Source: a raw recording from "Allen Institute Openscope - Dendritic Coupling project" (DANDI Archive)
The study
Awake, head-fixed mice, free to run on a wheel, are habituated to Gabor-patch sequences and natural movies whose patterns are violated in later sessions. A dual-beam two-photon mesoscope images two depths of visual cortex at once, to study coupling between apical dendrites and cell bodies.

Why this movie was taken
It is one of many recordings, not chosen for what it shows, and has movies in their habitual forward direction. Female mouse 698808 (Rbp4-Cre;Camk2a-tTA;Ai93, 87 days old), primary visual cortex; GCaMP6f in layer 5 pyramidal neurons, brighter when calcium rises. Left: nominal depth 15 µm, aimed at apical dendrites; right: 354 µm, aimed at cell bodies. Contrast is fixed but separate for each panel; a bright cell can ghost at the same spot in the other. Motion-corrected and denoised by the authors; 3 raw frames (9.5 Hz) averaged per frame, about 0.3 s apart, 0 to 50.12 s. Scale not recorded. Movies: 'Touch of Evil' 0.7-9.7 s; 'flower' 10.7-19.7, 20.7-29.7 and 30.7-39.8 s; 'worms' 40.8-49.8 s; blank screen between. Mean running speed is 0 until about 20 s, then 0-6 cm/s.

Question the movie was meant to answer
How does calcium activity in the two planes vary during familiar movies, and does dendrite-soma coupling depend on how well visual input matches predictions?

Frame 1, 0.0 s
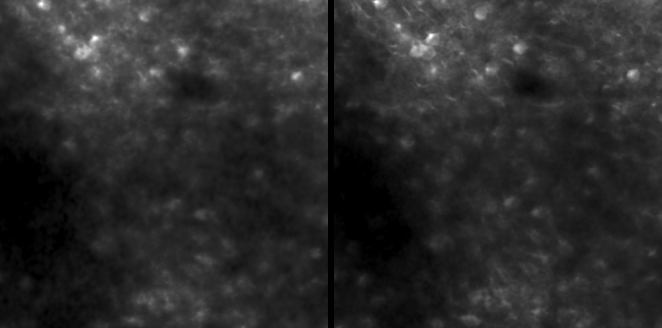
Layer 5 pyramidal neurons are the main output cells of visual cortex, and each works across two distant compartments. Its soma and basal dendrites lie deep and receive mostly local and feedforward input, while its apical dendrite climbs to a tuft in layer 1, where feedback from higher areas arrives. In other work, sodium spikes spread back up this trunk, and coincident tuft input can trigger dendritic calcium spikes that drive bursts of firing. GCaMP6f reports the calcium that enters with both. The experiment asks how tightly the two compartments move together when visual input is familiar rather than surprising.

At this moment the screen is blank and the mouse is still, so any activity is spontaneous. In the deep plane, a few rounded somata stand out, mostly in one corner, among fine neurites, while most of the labelled population is dim, consistent with sparse firing. A single frame cannot separate calcium from differences in expression. The darkest areas are probably blood vessels or the tissue they shade. The superficial plane repeats the same bright bodies at matching positions, more blurred, and lacks the surface vessels and fine branching dendrites that layer 1 of this same mouse shows in later sessions. Tufts should not mirror soma layout, so nearly all of this signal is probably ghosting from the deep plane, and shared brightness alone is not evidence of coupling.

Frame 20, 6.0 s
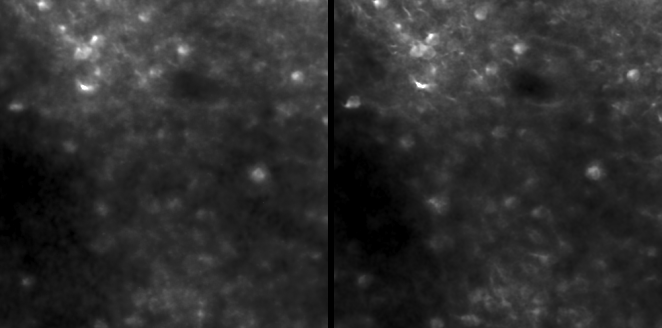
A few layer 5 neurons fire at separate times as *Touch of Evil* plays, while most of the population stays quiet. With the mouse still, running cannot explain this, but one showing cannot separate film-driven from spontaneous spikes. No broad response follows film onset. A crescent-shaped structure below the bright cluster, probably perinuclear cytoplasm or a short dendrite, flares from 1.9 s, peaks at 2.2 s and fades by 4.1 s, then flares again to about the same height at 6.0 s. Each flare loses half its signal in about 0.6 s, so these are probably two separate spike bursts. One isolated soma brightens from 5.0 s, peaks at 5.4 s and has partly dimmed by 6.0 s, while a soma above the large dark region peaks at 5.7 s. The cluster itself barely changes, so high baseline indicator or resting calcium is more likely than bursting there.

The crescent and soma signals recur at matching positions in the superficial plane, as ghosting predicts, so they do not show tuft-soma coupling. Small superficial spots at 6.0 s also have weak deep counterparts, so none needs a separate source.

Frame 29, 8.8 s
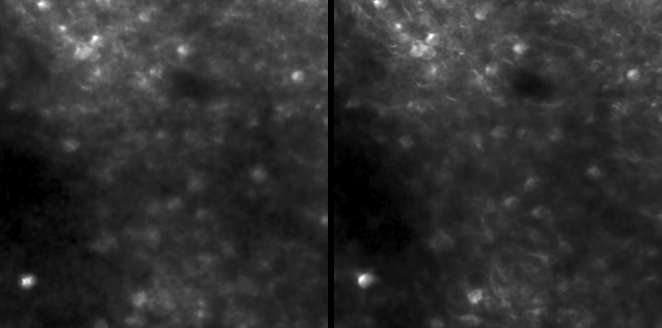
Activity passes from one small set of layer 5 neurons to another, with a quiet stretch between. An isolated soma that was already bright at 6.0 s peaks at 6.3 s, then dims over the next one to two seconds, while the crescent has largely faded by 6.9 s. Their firing has probably stopped or slowed, leaving pumps and exchangers to clear the calcium. Few cells stand out from 7.6 to 7.9 s. A different soma, beside the dark region, then begins to rise at 8.2 s and is strongly bright by 8.8 s, suggesting a burst that builds or repeats. By then another soma and several fainter cells have also brightened.

This near-coincidence could reflect a shared film feature or a spontaneous population event; repeats would be needed to tell. The mouse is still, so running is not the cause. The two strongest new somata again appear at matching superficial positions, most simply as ghosts, so coupling remains untested.

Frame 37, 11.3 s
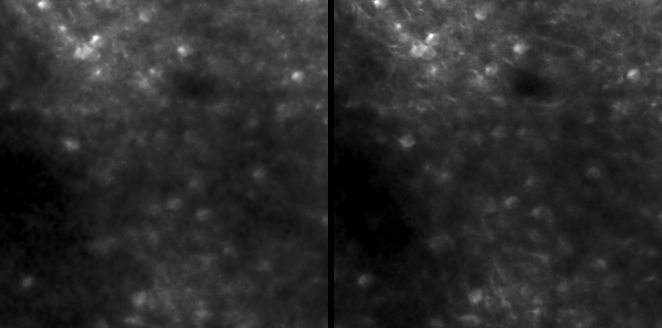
Layer 5 neurons keep firing in brief, staggered episodes as the film ends, and the blank screen does not silence them. The soma that was strongly bright at 8.8 s has dimmed greatly by 9.8 s, as expected once a burst stops and calcium is cleared. Another soma flares at 9.1 s, then an elongated profile, probably a proximal dendrite or an obliquely cut cell, brightens by 9.8 s.

A soma at the edge of the dark region jumps between 9.8 and 10.1 s, just after film offset, and stays bright at 10.4 s. A short process attached to it lights up too, showing that calcium rises in the proximal neurite as well as the soma. Two small neighbours and a more distant cell join by 10.4 s. These could be offset responses or spontaneous firing. Most fade by 11.3 s, with no broad response to *flower* onset at 10.7 s.

The superficial plane mirrors the strongest flares in place and time, again favouring ghosting over tuft activity.

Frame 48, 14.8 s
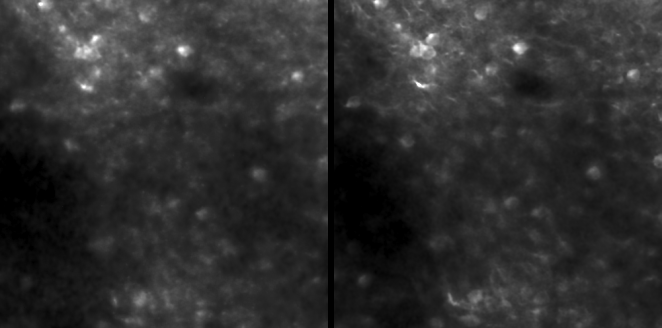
Two loosely grouped bouts of firing break a quiet start to *flower*, and much of the firing comes from neurons already active during *Touch of Evil*. From 11.3 to 12.6 s, calcium left from the offset activity declines and few cells fire. At 13.2 s the isolated soma that burst at 5.4 and 6.3 s flares again, together with the soma above the large dark region that had joined it at 5.7 s, whose short process lights up too. Both fade substantially by 14.2 s, as expected from GCaMP6f after a brief burst.

By 14.8 s a different set is active: the crescent flares again, a thin, bent process lights up far from it, and the soma beside the small dark patch brightens, as does one at the field's edge. The bent process is probably a dendrite or a rim of cytoplasm around an unlabelled nucleus. The paired somata and the crescent have now fired during two different films, so their firing is not exclusive to either; shared input, a common visual feature or spontaneous bursting could bring them together. Running cannot.

The main flares all have simultaneous superficial counterparts with the same layout, so ghosting remains the simplest reading.

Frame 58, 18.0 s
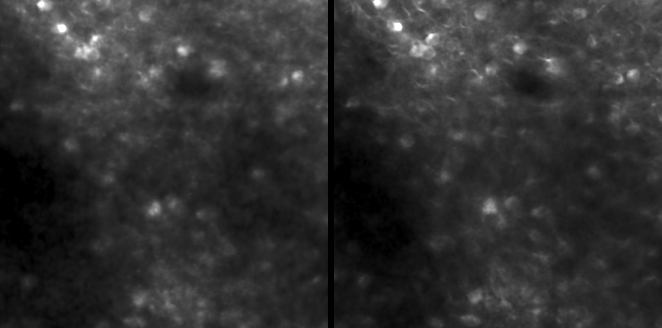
Two more bouts of sparse firing, separated by about a second of relative quiet, use largely different layer 5 neurons. Between 14.8 and 15.4 s, three widely separated somata flare: one at the field's edge, one above the large dark region (probably the cell that flared at 13.2 s) and one beside the bent process. They fade substantially by 16.4 s, consistent with short bursts followed by calcium clearance. The bent process dims as its neighbouring soma brightens, so the two probably belong to different cells.

At 17.0-17.3 s, a thin process near the bright cluster flares, probably a dendrite whose soma lies out of plane. By 18.0 s, a compact soma near the cluster, a roughly triangular soma in mid-field and a structure beside the small dark patch are active. The mouse is still; repeats of *flower* will test whether these times are film-locked. The superficial plane again mirrors the main flares, consistent with ghosting.

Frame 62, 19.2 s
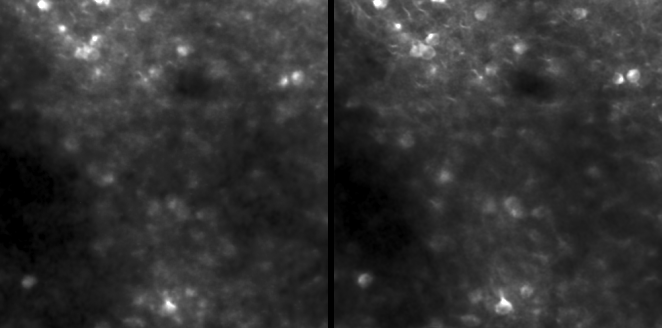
Layer 5 activity shifts from single staggered bursts to a near-synchronous one, as at least five separate neurons brighten within about 0.3 s. First, the compact soma near the bright cluster and the triangular mid-field soma dim by 18.6 s, consistent with the end of brief firing. A bent process beside the large dark region rises from 18.3 s, peaks around 18.6-18.9 s and fades, probably a dendrite or thin slice of a cell. A soma at the field's edge flares at 18.6 s and stays bright.

At 19.2 s a soma with a tapering process, probably its proximal dendrite, flares strongly, joined by an isolated soma, two adjacent cells and several fainter ones. *Flower* is still playing, so this is not an offset response. A shared film feature, a spontaneous population event or rising arousal before running begins near 20 s could each explain it. The bent process is faint superficially while bright somata are clearly mirrored, which still fits ghosting.

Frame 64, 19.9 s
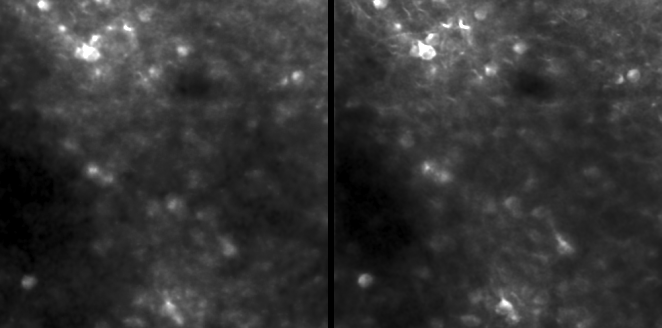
The near-synchronous bout spreads to new layer 5 neurons as *flower* ends, with recruitment staggered rather than simultaneous. By 19.5 s, while the film is still on, one neuron in the bright cluster flares, its cytoplasm and a short process lighting up around a dimmer nucleus, from which GCaMP6f is largely excluded. It stays bright at 19.9 s, so this cluster is not just high baseline: at least one member can burst strongly.

By 19.9 s, around film offset at 19.7 s, a second soma joins its already active neighbour, the soma beside the small dark patch brightens, and a spindle-shaped cell flares along with its proximal dendrite. Curved profiles near the cluster also light up. Meanwhile the tapering soma and the adjacent pair dim as calcium clears. Offset responses, spontaneous activity or arousal before running could explain the later recruits, but offset cannot explain the cluster neuron. The superficial plane mirrors these flares, still favouring ghosting.

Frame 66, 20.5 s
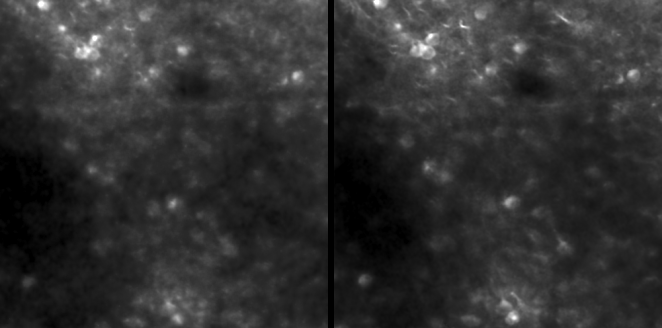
The near-synchronous bout winds down during the blank screen, while a few other layer 5 neurons fire late. The cluster neuron, the curved profiles near it, the adjacent pair and the spindle-shaped cell all dim by 20.5 s. Most of this loss comes within 0.6 s, consistent with bursts stopping and pumps clearing calcium faster than new spikes admit it. The cluster's somata still show bright cytoplasm around dimmer nuclei, so some of their brightness is baseline.

Against this decline, a mid-field soma jumps by 20.2 s and remains bright at 20.5 s. By then a compact soma near the field's lower edge and a thin, isolated process above the small dark patch have also flared. The process is probably a dendrite of a cell out of plane. Film offset, spontaneous firing or arousal as running begins could recruit these cells, but activity does not rise broadly.

The two somata are mirrored superficially and the thin process has only a faint counterpart, as expected if ghosts of thin structures are blurred and dim.

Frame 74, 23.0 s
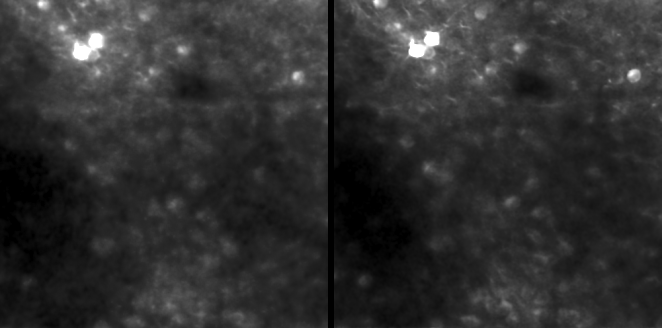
Two neighbouring layer 5 neurons in the bright cluster burst strongly, ending about 1.5 s with little other firing. The late recruits from the blank, including the mid-field soma, the lower-edge soma and the thin process, fade by 20.8-21.4 s as calcium clears, and *flower* onset at 20.7 s evokes no broad response. A soma at the margin of the large dark region flares alone at 22.4 s. By 22.7 s the upper cluster neuron has flared while its neighbour has risen less, and by 23.0 s both saturate the display, so peak calcium cannot be compared. The third adjoining soma, which had burst without them at 19.5 s, barely changes, arguing against a shared optical flare and for selective recruitment, perhaps by common input or a direct connection.

This is 2.0-2.3 s into the second *flower*. No matching cluster burst was seen at that point in the first, so the film alone does not reliably drive it. The mouse may now be running, so arousal or locomotion could contribute, as could spontaneous firing. The superficial plane copies even the unequal rise of the pair, again pointing to ghosting.

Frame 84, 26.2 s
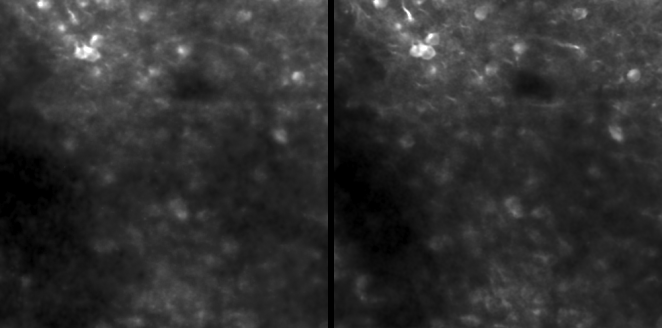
The burst in the bright cluster passes from one layer 5 neuron to the next. The upper neuron dims by 23.6 s, losing half its signal in about 0.5 s, while its lower neighbour stays near its peak through 24.6 s and needs about 2.6 s to fall by half. That far outlasts GCaMP6f decay after a short burst, so its firing probably continued or repeated. The third neuron, quiet at 23.0 s, flares at 24.6 s. It had also burst at 19.5 s without the other two, so it is not tied to them and here joins about 1.5 s late. This favours staggered shared drive or independent firing over a single synchronous input. By 26.2 s, cytoplasm is again distinct from darker nuclei as calcium clears.

Elsewhere, a soma near the lower edge flares briefly at 23.3 s and one at the upper edge by 24.0 s. A thin process above the cluster lights up at 25.5 s, probably a dendrite. By 26.2 s, a longer process near the small dark patch and several scattered somata are active, with *flower* still playing.

Both processes have dim superficial counterparts, so thin structures can ghost visibly when bright enough, and coupling remains unproven.

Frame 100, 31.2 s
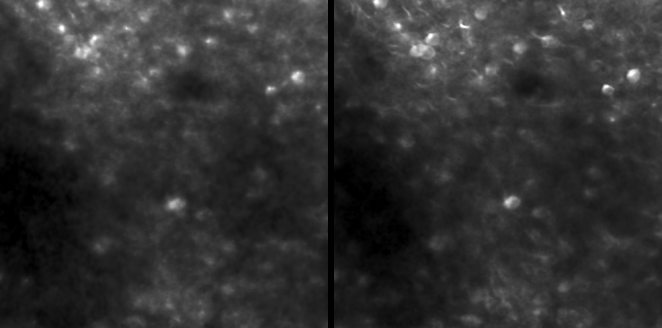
Layer 5 firing returns to small, staggered groups late in *flower*, then a new set of cells becomes active around the film's restart. In the bright cluster the third neuron bursts again at 27.4 s while its two neighbours stay near their earlier level, then dims as calcium clears. The long process near the small dark patch has faded by 27.1 s. A small cell near the field's edge is bright around 27.1 s and again at 28.7 s, suggesting repeated bursts. A soma near the large dark region flares at 27.7 s, dims, then flares again at 29.6 s with a neighbour below it, consistent with separate bursts. Another soma is active at 30.3 s, during the blank.

By 31.2 s, 0.5 s into the third *flower*, a mid-field soma, two cells near the edge and several fine processes are bright. One edge cell was a faint ring at 30.3 s and was already rising at 30.6 s, at or just before film onset, so calcium rose quickly in a labelled neuron and onset probably did not start it. Neither earlier *flower* onset evoked a comparable bout, so onset alone is not reliably sufficient; running-related arousal or spontaneous firing could contribute. Superficial signals still mirror these flares.

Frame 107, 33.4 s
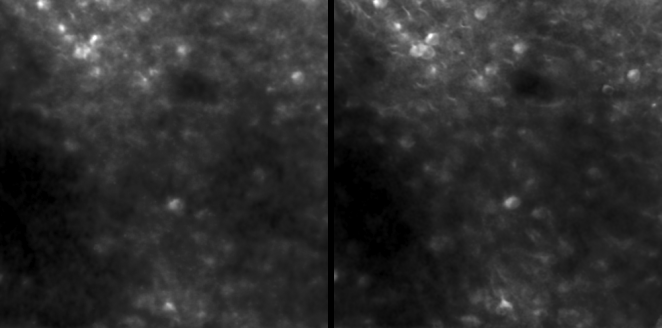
The bout that followed *flower* onset breaks up because each layer 5 neuron stops firing on its own schedule. The mid-field soma peaks at 31.5 s, falls by more than half as calcium clears, then rebounds at 32.8 s to about four fifths of its first peak, so it probably fired a second burst. The fine processes have mostly faded by 31.8 s. The small ring-like cell near the field's edge dims, flares again at 32.2 s and returns to a faint ring by 33.1 s, which also fits two separate bursts. Its neighbour does not flare again, so the two were not locked to one shared drive.

Two small structures brighten at 32.5 s. One is the soma at the large dark region's margin, which had flared at nearly the same point in the second *flower*, a possible film-locked response. A triangular cell near the lower edge flares at 33.1-33.4 s with short tapering processes, probably proximal dendrites. The bright cluster shows no strong burst like the one 2.0-2.3 s into the second *flower*, so the film alone does not reliably drive that burst. Arousal or spontaneous firing may set which cells respond.

The superficial plane mirrors the triangular cell, but the edge cell's second flare only weakly, so the match is not perfect; this alone does not establish independent tuft activity.

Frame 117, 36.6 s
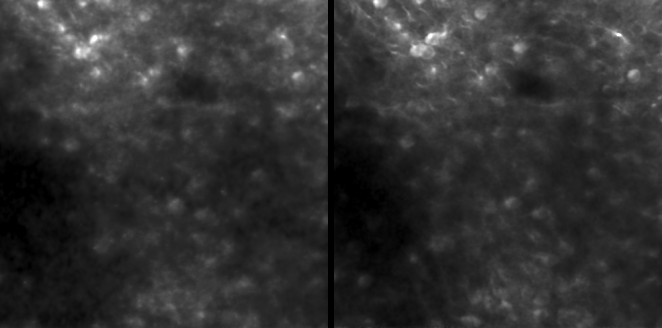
Layer 5 neurons fall nearly quiet midway through the third *flower*, then a new, selective bout begins. The triangular cell has faded by 34.0 s and the mid-field soma dims by 35.0 s, as expected when firing stops and calcium is cleared. An upper-edge soma is bright at 34.0-34.4 s. It had flared at the same point of the second *flower*, which could mean film-locked firing, but a tissue shift at this moment may have brought more of it into view.

After about a second with no clear new flares, a slender process far from the bright cluster is strongly bright by 36.6 s, together with the cluster's upper neuron and an adjoining process; its lower neighbours change little. The slender process is probably a dendrite or obliquely cut cell. Mean running speed is back to zero from 35 s and the film is continuing, so neither locomotion nor onset or offset explains this bout well; film content, arousal without running or spontaneous firing could.

The superficial counterpart of the slender process is a spot with a rounder patch beside it. This could be a ghost focused at a slightly different depth, or include independent signal, so it cannot establish dendrite-soma coupling.

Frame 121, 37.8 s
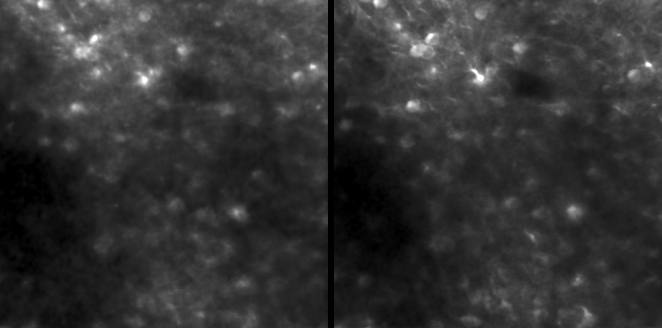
Layer 5 firing moves through the field as a staggered sequence and then gathers at 37.8 s, when several widely spaced neurons are active together. The slender process from 36.6 s dims over the next 0.6 s, while a second, lower one rises at 36.9 s, peaks at 37.2 s and is nearly gone by 37.8 s. That rapid rise and decay fits a short burst, probably in a dendrite or thin slice of a cell. A soma above the large dark region brightens at 37.2 s and stays bright, suggesting continued firing.

By 37.8 s, a neuron beside the small dark patch flares abruptly, with calcium filling its soma and short process. A mid-field soma that began rising at 37.5 s is also bright, as are a compact structure near the edge and a lower process. Film content, arousal or spontaneous activity could recruit them, but film offset is still two seconds away.

The second process's superficial counterpart is a rounder patch that rises and falls with it, favouring a defocused ghost over independent tuft calcium.

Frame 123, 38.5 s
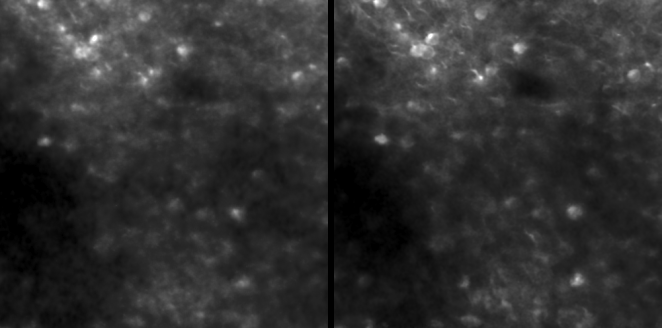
The gathering of active layer 5 neurons at 37.8 s breaks up within about 0.6 s, and firing passes to other cells while *flower* continues. The neuron beside the small dark patch stays bright at 38.1 s, then drops sharply by 38.5 s, leaving its soma and short process only moderately bright. The soma above the large dark region fades steadily over the same interval, as expected when bursts end and calcium is cleared. The mid-field soma dims only modestly, probably because a few further spikes slow its decline.

Meanwhile, a soma at the margin of the large dark region, barely visible at 37.8 s, rises by 38.1 s and is brighter still at 38.5 s. A lower-field soma and a small cell some distance from it also brighten, as does the soma above the small dark patch. This handover argues against one sustained, shared drive, but not against film or arousal input.

The margin soma and, more dimly, the lower-field soma are mirrored superficially. The small cell rises too little for a ghost to be detectable, so its missing copy says nothing about independence.

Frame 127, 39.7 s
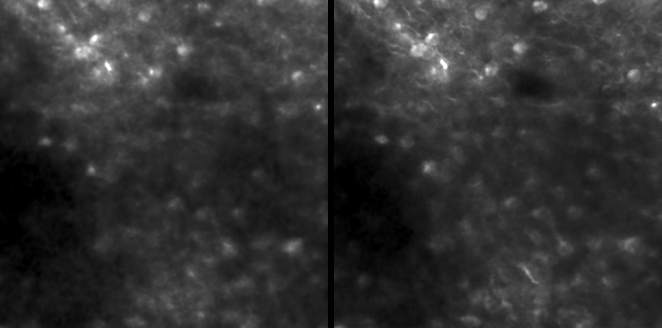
Layer 5 firing again passes through a staggered relay, then gathers into a wider bout as the third *flower* ends. The mid-field, lower-field and first margin somata dim from 38.5 s as calcium is cleared. A second soma at the dark region's margin, barely visible at 38.8 s, flares at 39.1 s, stays bright at 39.4 s and has begun to fade by 39.7 s, a course that fits a short burst. A compact structure at the field's edge instead climbs steadily from 39.1 to 39.7 s, suggesting repeated spikes.

At 39.7 s a short process below the bright cluster flares abruptly, probably a dendrite, with upper-edge somata and a slender lower process. The soma beside the small dark patch begins to rise, as do three lower-field neurons, one of them the spindle-shaped cell with the long process that had flared around the first *flower* offset. Offset is due at 39.8 s, so it probably cannot have triggered them; film content, arousal or spontaneous firing could.

Most flares are mirrored superficially. The slender process is copied only as a faint blur, at about the strength expected of a ghost, and the brightest superficial lower-field patch matches one of the three rising deep neurons.

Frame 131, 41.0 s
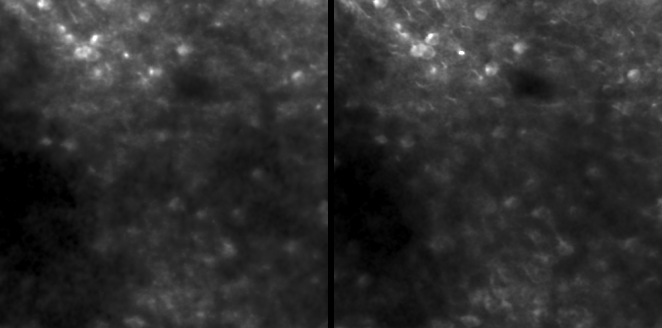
The bout gathering at the end of the third *flower* peaks around offset, then collapses within about a second. By 40.0 s the soma beside the small dark patch flares strongly, and three lower-field neurons peak together, one with calcium rising along its long tapering process, probably a proximal dendrite. All four had begun to rise by 39.7 s, just before offset at 39.8 s, so offset probably did not start them, though it could have added to the peak. The dark-patch soma and the tapering neuron also brightened around the first *flower* offset. The shared timing could reflect a feature at the film's end, anticipation of the blank, arousal or chance.

The dark-patch soma stays bright at 40.3 s and drops by 40.7 s. The lower-field cells and the processes from 39.7 s have mostly faded by 40.7-41.0 s, as calcium clears. One compact spot near the bright cluster instead appears at 40.7 s, just before *worms* begins, and grows by 41.0 s, perhaps a dendrite cut end-on. The new film has evoked no broad early response.

The superficial plane repeats the dark-patch soma and the larger lower-field neurons together with their deep sources, as ghosts would.

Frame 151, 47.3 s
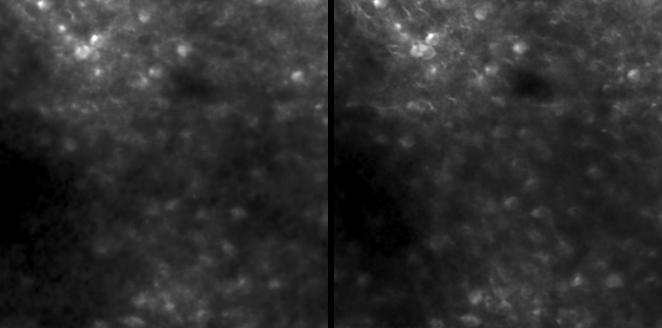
Layer 5 neurons fire in separate selective bouts during *worms*, with no sustained rise across the population. A short structure above the small dark patch flares at 41.6 s, and the compact spot near the bright cluster fades by 41.9 s. The lower-field soma with the long tapering process then fires its strongest burst so far, peaking at 42.2 s. It had flared around the third *flower* offset, but this burst comes mid-film, so its firing is not confined to offsets. It loses half its signal in about 0.7 s and is near baseline by 44.1 s, ordinary clearance after a burst.

At 43.8-44.4 s the cluster's third neuron bursts alone, its cytoplasm ringing a dimmer nucleus, while the other two change little. It fired this way at 19.5 and 27.4 s, so it is probably driven separately from its neighbours. A flattened cell at the lower edge and a thin process flare too; all have dimmed by 45.1 s as calcium clears. At 45.7-46.0 s a lower-field soma active in both earlier films flares again, and by 46.3 s several fine processes around and below the cluster light up, possibly dendrites of one or more out-of-plane neurons; most fade by 47.3 s. Film content, arousal or spontaneous firing could drive these bouts. The superficial plane mirrors the main flares, again consistent with ghosting.

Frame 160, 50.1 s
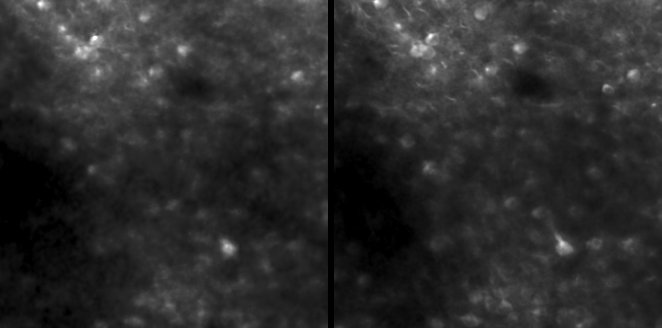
Layer 5 firing passes through a relay of single neurons late in *worms*, then a group seen once before becomes active as the film ends. At 47.9 s a mid-field soma flares with a few fine processes, then fades over about a second as calcium is cleared. A triangular lower-edge neuron peaks at 48.2 s and is near baseline by 49.2 s, while a soma beside the large dark region rises from 48.5 s and stays bright through 49.8 s, suggesting repeated spikes.

The lower-field neuron with the tapering process then brightens at 49.8 s and more strongly at 50.1 s, calcium filling its soma and process. By 50.1 s the two neighbours that rose with it around the third *flower* offset have joined more weakly. Those two were otherwise silent, so this recurrence suggests shared input to the three cells. The rise coincides with offset too closely to assign a cause. The ring-like cell near the field's edge also brightens again; arousal or spontaneous firing could contribute.

The superficial plane copies the tapering neuron's soma but hardly its process, as a defocused ghost would. The recording thus shows sparse, shifting somatic activity, but leaves tuft-soma coupling untested.

